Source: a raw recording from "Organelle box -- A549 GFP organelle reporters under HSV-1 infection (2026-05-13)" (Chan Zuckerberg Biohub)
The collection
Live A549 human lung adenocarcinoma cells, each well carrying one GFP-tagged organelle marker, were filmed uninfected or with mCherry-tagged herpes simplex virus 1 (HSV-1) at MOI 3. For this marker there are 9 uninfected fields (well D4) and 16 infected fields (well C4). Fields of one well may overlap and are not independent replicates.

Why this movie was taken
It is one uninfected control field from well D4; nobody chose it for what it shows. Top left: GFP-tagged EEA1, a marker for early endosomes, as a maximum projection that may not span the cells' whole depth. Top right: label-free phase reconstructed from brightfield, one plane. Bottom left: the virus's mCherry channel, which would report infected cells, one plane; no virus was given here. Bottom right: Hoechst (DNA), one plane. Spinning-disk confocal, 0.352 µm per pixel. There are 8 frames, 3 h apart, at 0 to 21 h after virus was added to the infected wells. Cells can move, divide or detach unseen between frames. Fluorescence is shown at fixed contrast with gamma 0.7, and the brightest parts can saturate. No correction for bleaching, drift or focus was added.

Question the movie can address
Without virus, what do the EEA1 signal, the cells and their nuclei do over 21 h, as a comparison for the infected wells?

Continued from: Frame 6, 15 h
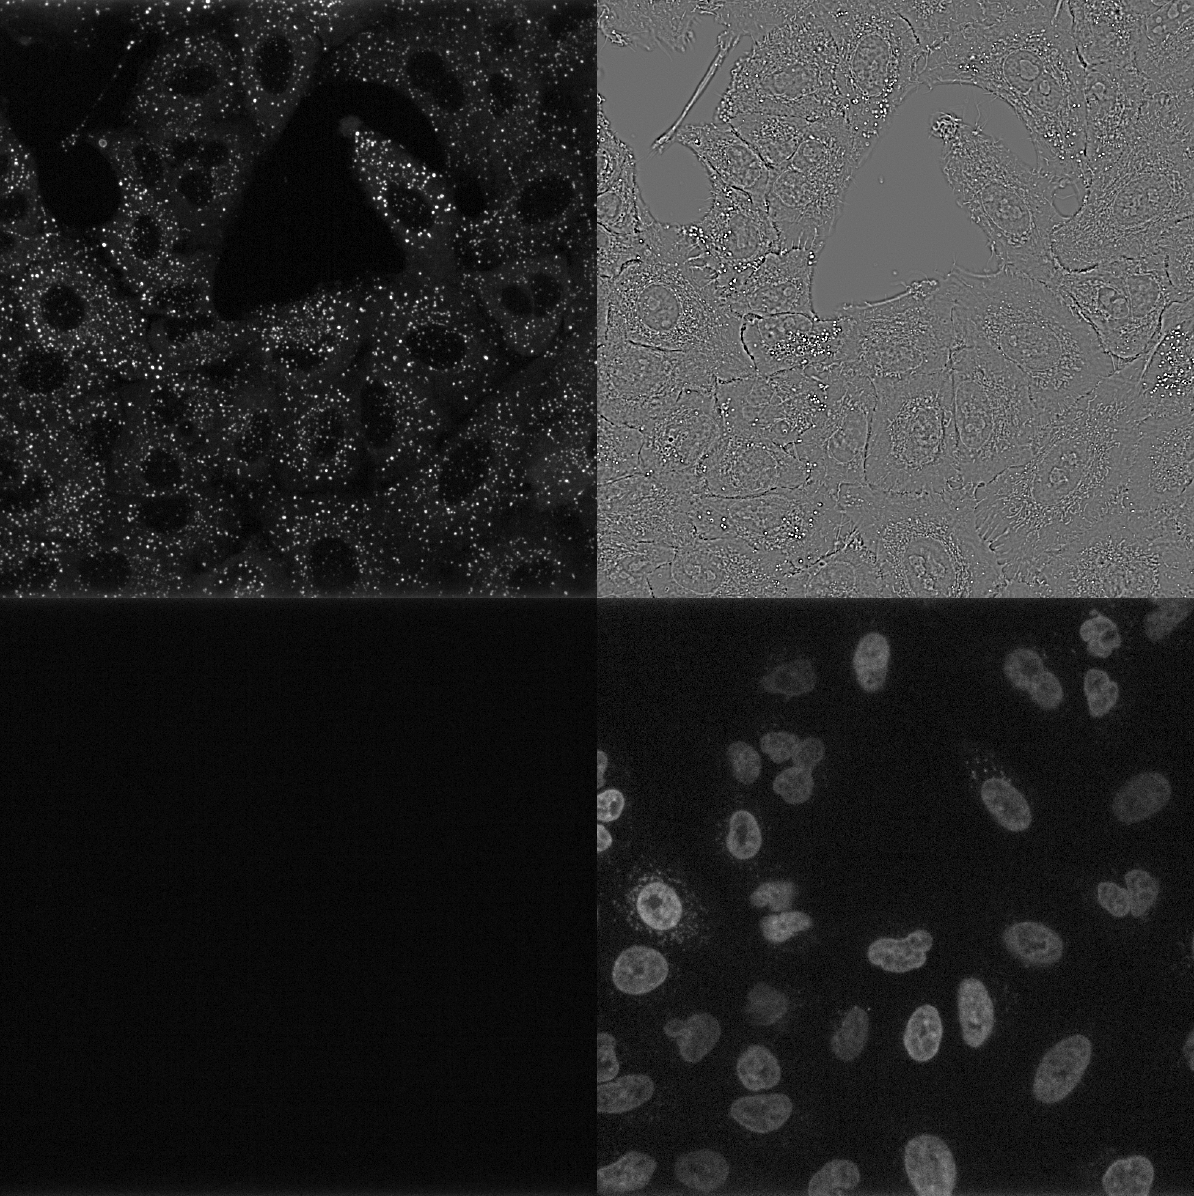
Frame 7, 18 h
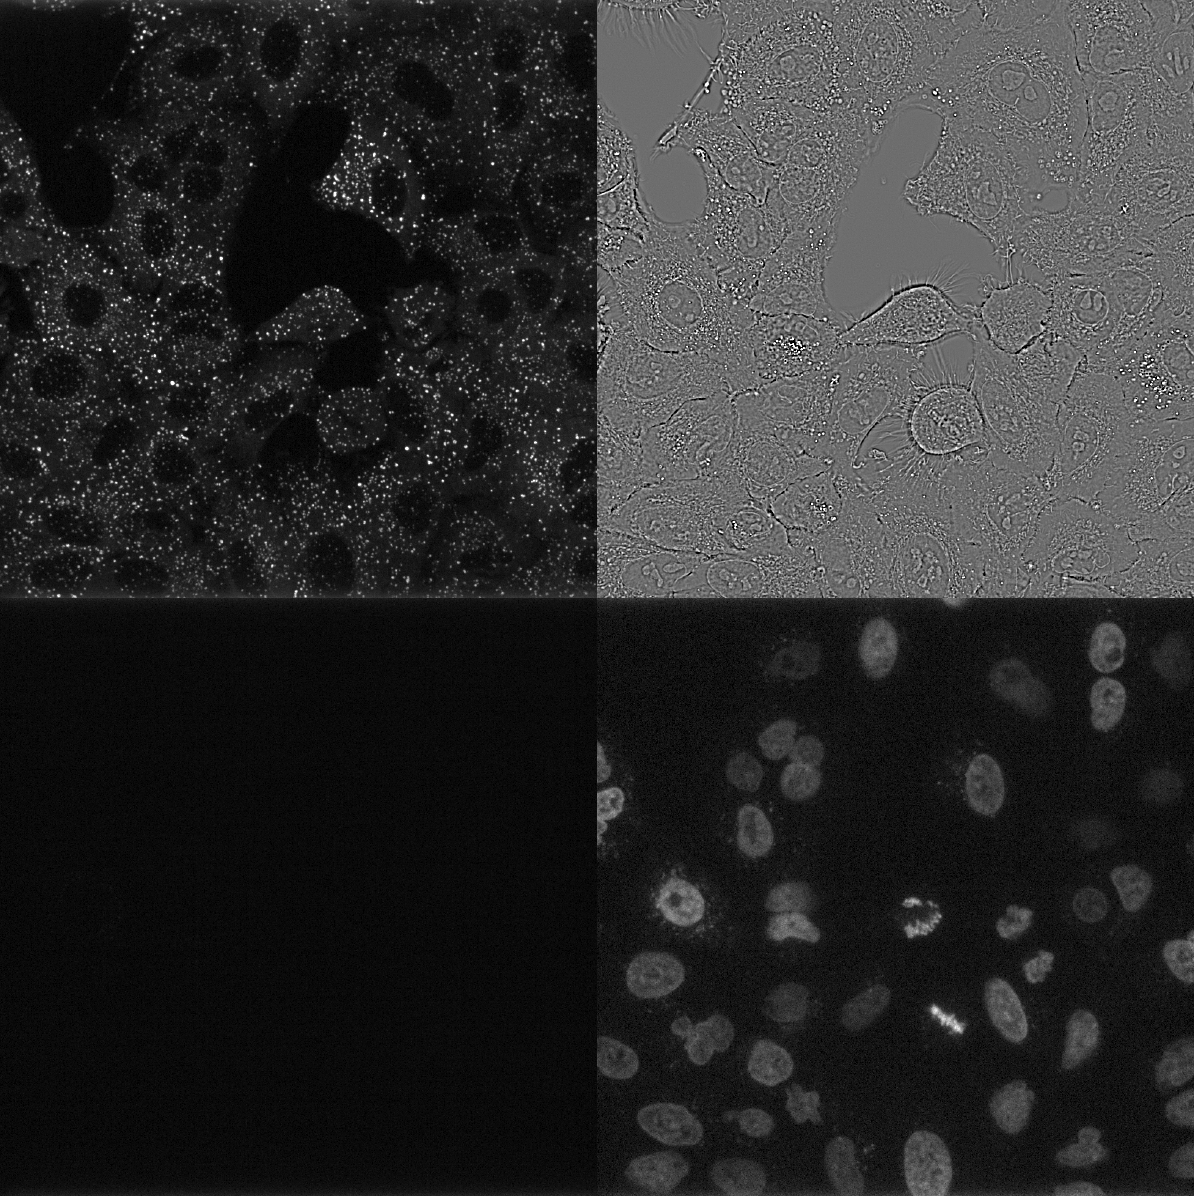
The epithelium is dividing, now caught directly. One cell has rounded up, with its chromosomes aligned in a compact metaphase bar seen edge-on. Above it, the lower island's uppermost cell has condensed chromosomes in an open ring, fitting prometaphase; its lobed nucleus at 15 h evidently did not block mitotic entry. Nearby, two small, crumpled nuclei replace one oval nucleus, probably newly re-formed daughters, and in the lower left island a crumpled nucleus and a small oval one likewise stand where a single large oval lay. These stages strongly support my earlier inferred divisions.

The rounding cells have pulled in their margins, exposing substrate crossed by retraction fibres, which in other cells guide daughter respreading (PMC7614879). EEA1 puncta persist in both mitotic cells, about 50 in each and at least as dense as in the rest of the field, while the dim haze fills the former nuclear region, as expected once the envelope breaks down.

The crumpled pair near the upper right is now smooth and oval, so envelope recovery took more than three hours there. The paired nuclei on the right have separated, as expected of sister cells. The former bridging cell has withdrawn its long tip and broadened, with endosomes crowded beside the gap.

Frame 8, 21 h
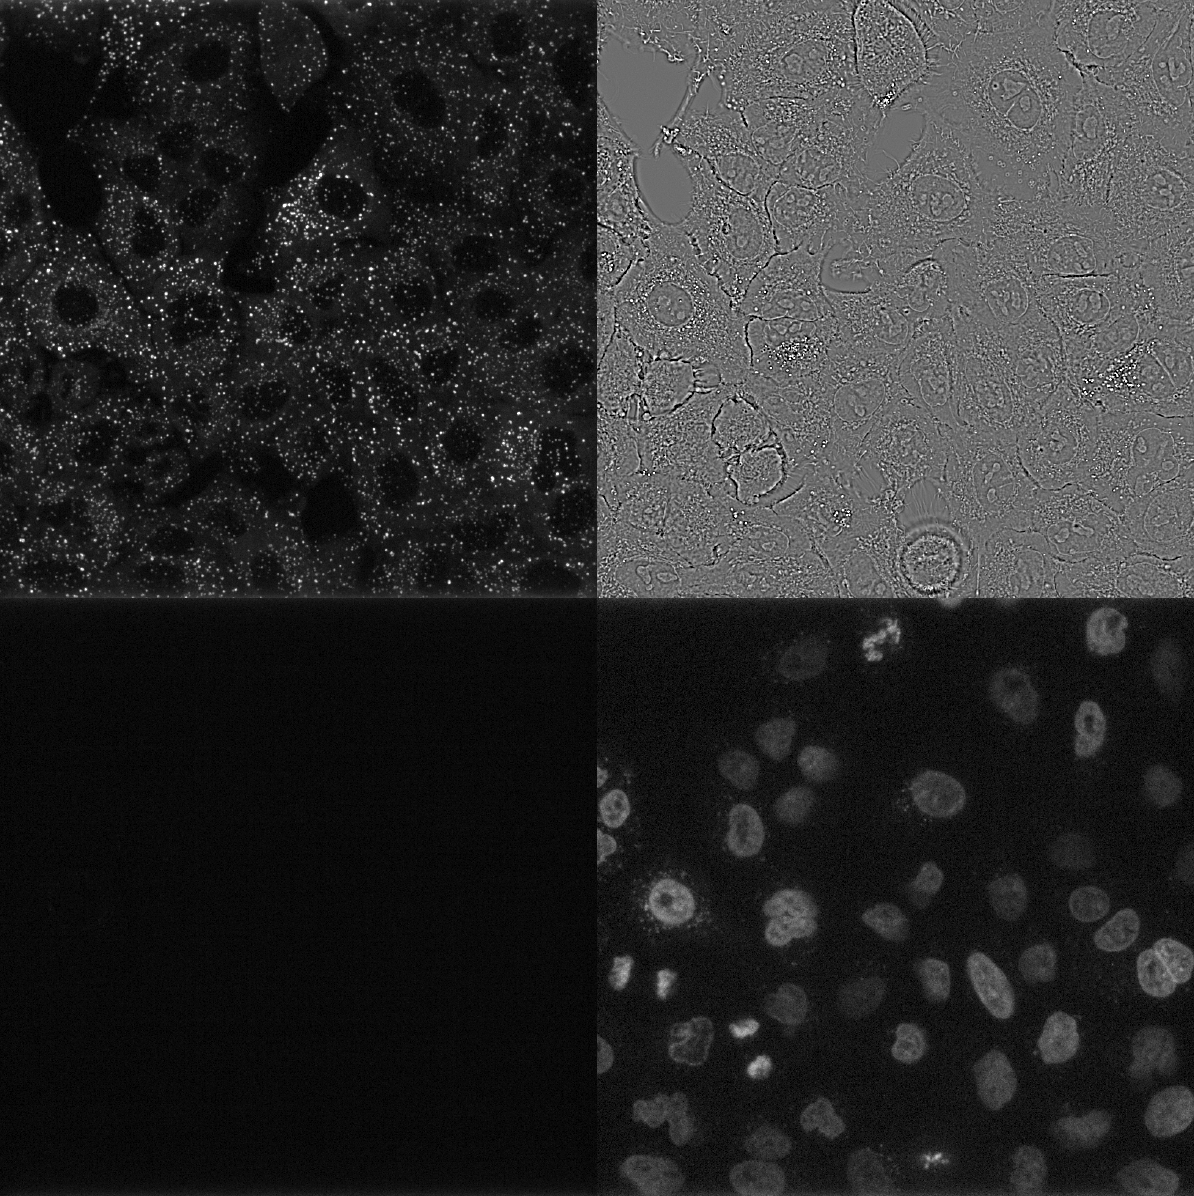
The epithelium completes the divisions caught at 18 h and starts new ones. Four compact nuclei now occupy the sites of the metaphase cell and the prometaphase cell, as expected if each produced two daughters, and the nearby crumpled pair has rounded. Their cells have flattened again, re-covering much of the exposed substrate. In the left island, two oval nuclei have given way to paired compact chromatin masses, probably telophase; one pair lies in two small, abutting rounded cells. Two other cells, at the top and bottom of the field, contain condensed chromosomes, fitting early mitosis.

The former bridging cell has carried its nucleus and endosome-rich front about 16 µm farther into the gap, now much narrower, so migration and daughter respreading both help close it; cells cover about 93% of the field. The upper-right pair has become indented again, so my envelope recovery was not lasting.

The top mitotic cell keeps about 50 EEA1 puncta, as many as occupied the same area before it rounded, but they lie mostly toward its margin, leaving only haze around the chromosomes. The spindle probably excludes these endosomes; in other human cells EEA1 is depleted from endosomes on the spindle (PMC6163544). Elsewhere EEA1 remains dispersed. Crowding, lobed nuclei and mitotic rounding are therefore part of the uninfected baseline.

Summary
EEA1 tethers early endosomes by binding Rab5 and PI3P, helping incoming vesicles fuse. In these uninfected cells, EEA1-GFP marks dispersed puncta over a dim haze, probably cytosolic, throughout the 21 h. Around those endosomes, the cells migrate, spread and proliferate. At 0 h they form islands separated by open substrate. From 3 to 9 h, elongated and edge cells carry endosome-filled protrusions into the gaps and the islands begin to join. At 9, 12 and 15 h, pairs of smaller nuclei replace single ones, suggesting divisions between frames. The 18 h frame shows metaphase and probable prometaphase directly; by 21 h four compact nuclei occupy those sites, while other cells are in early mitosis or telophase. Visible nuclei rise from about 35 to between 50 and 60, although migration across the field's edges contributes. Division, spreading and migration together raise cell cover from about 60% to 93% of the field, leaving small gaps. Many nuclei are lobed or indented, some transiently, so envelope shape is dynamic without virus.

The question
Without virus, EEA1 stays punctate and dispersed: puncta density holds at 72 to 78 per 1000 µm² of cell from 0 to 21 h. Puncta peaks and the haze both dim by about a fifth, as bleaching, dilution or focus would produce; EEA1 leaving endosomes should instead have raised the haze. Two other fields of this well show the same steady density (72 to 82), whereas in the one infected field measured it falls from 72 to 17, so the measurement can detect a loss. Local exceptions are crowding toward protrusive fronts (9 to 21 h) and a clearing around the chromosomes of one mitotic cell (21 h). The cells survive, close most gaps (12 to 21 h) and divide (seen directly at 18 and 21 h). Nuclei move, lobe and smooth, and become more numerous. The virus channel stays dark. Three-hour gaps prevent tracking of single endosomes, and their size was not measured. Fields of one well are not independent replicates.

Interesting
1. One left-island cell keeps a single nucleus of nearly constant size throughout while neighbours apparently divide, and resolvable Hoechst specks around it rise from about 7 (0 h) to nearly 40 (15 h), then about 30. It may be cycle-arrested, with dye in lysosomes or stained mitochondrial DNA. The specks are clear, though better focus may add to the rise; they also lie beside other nuclei and in other control fields, so they are not a sign of arrest, which is a weak guess. Test with LysoTracker, a mitochondrial marker, EdU and p21.

2. Mitotic cells keep their EEA1 puncta, at interphase density or above, but the top mitotic cell at 21 h holds them mostly near its margin, with few around the chromosomes. The spindle may exclude EEA1 endosomes at one stage. Confidence is low: the metaphase and prometaphase cells at 18 h show no such broad clearing, and rounding changes the projection. Test with minute-scale z-stacks using Rab5, APPL1, tubulin and chromatin markers.

3. A large upper-right cell holds two abutting nuclear bodies from 0 h. Hoechst blurs them into one oval at 21 h, but phase still shows a seam between two parts, each with its own nucleolus, so they have pressed together rather than clearly merged. Two nuclei, or one deeply cleft nucleus, could explain it. Confidence is good for persistence and low for which it is. Test with lamin imaging in three dimensions and faster tracking.

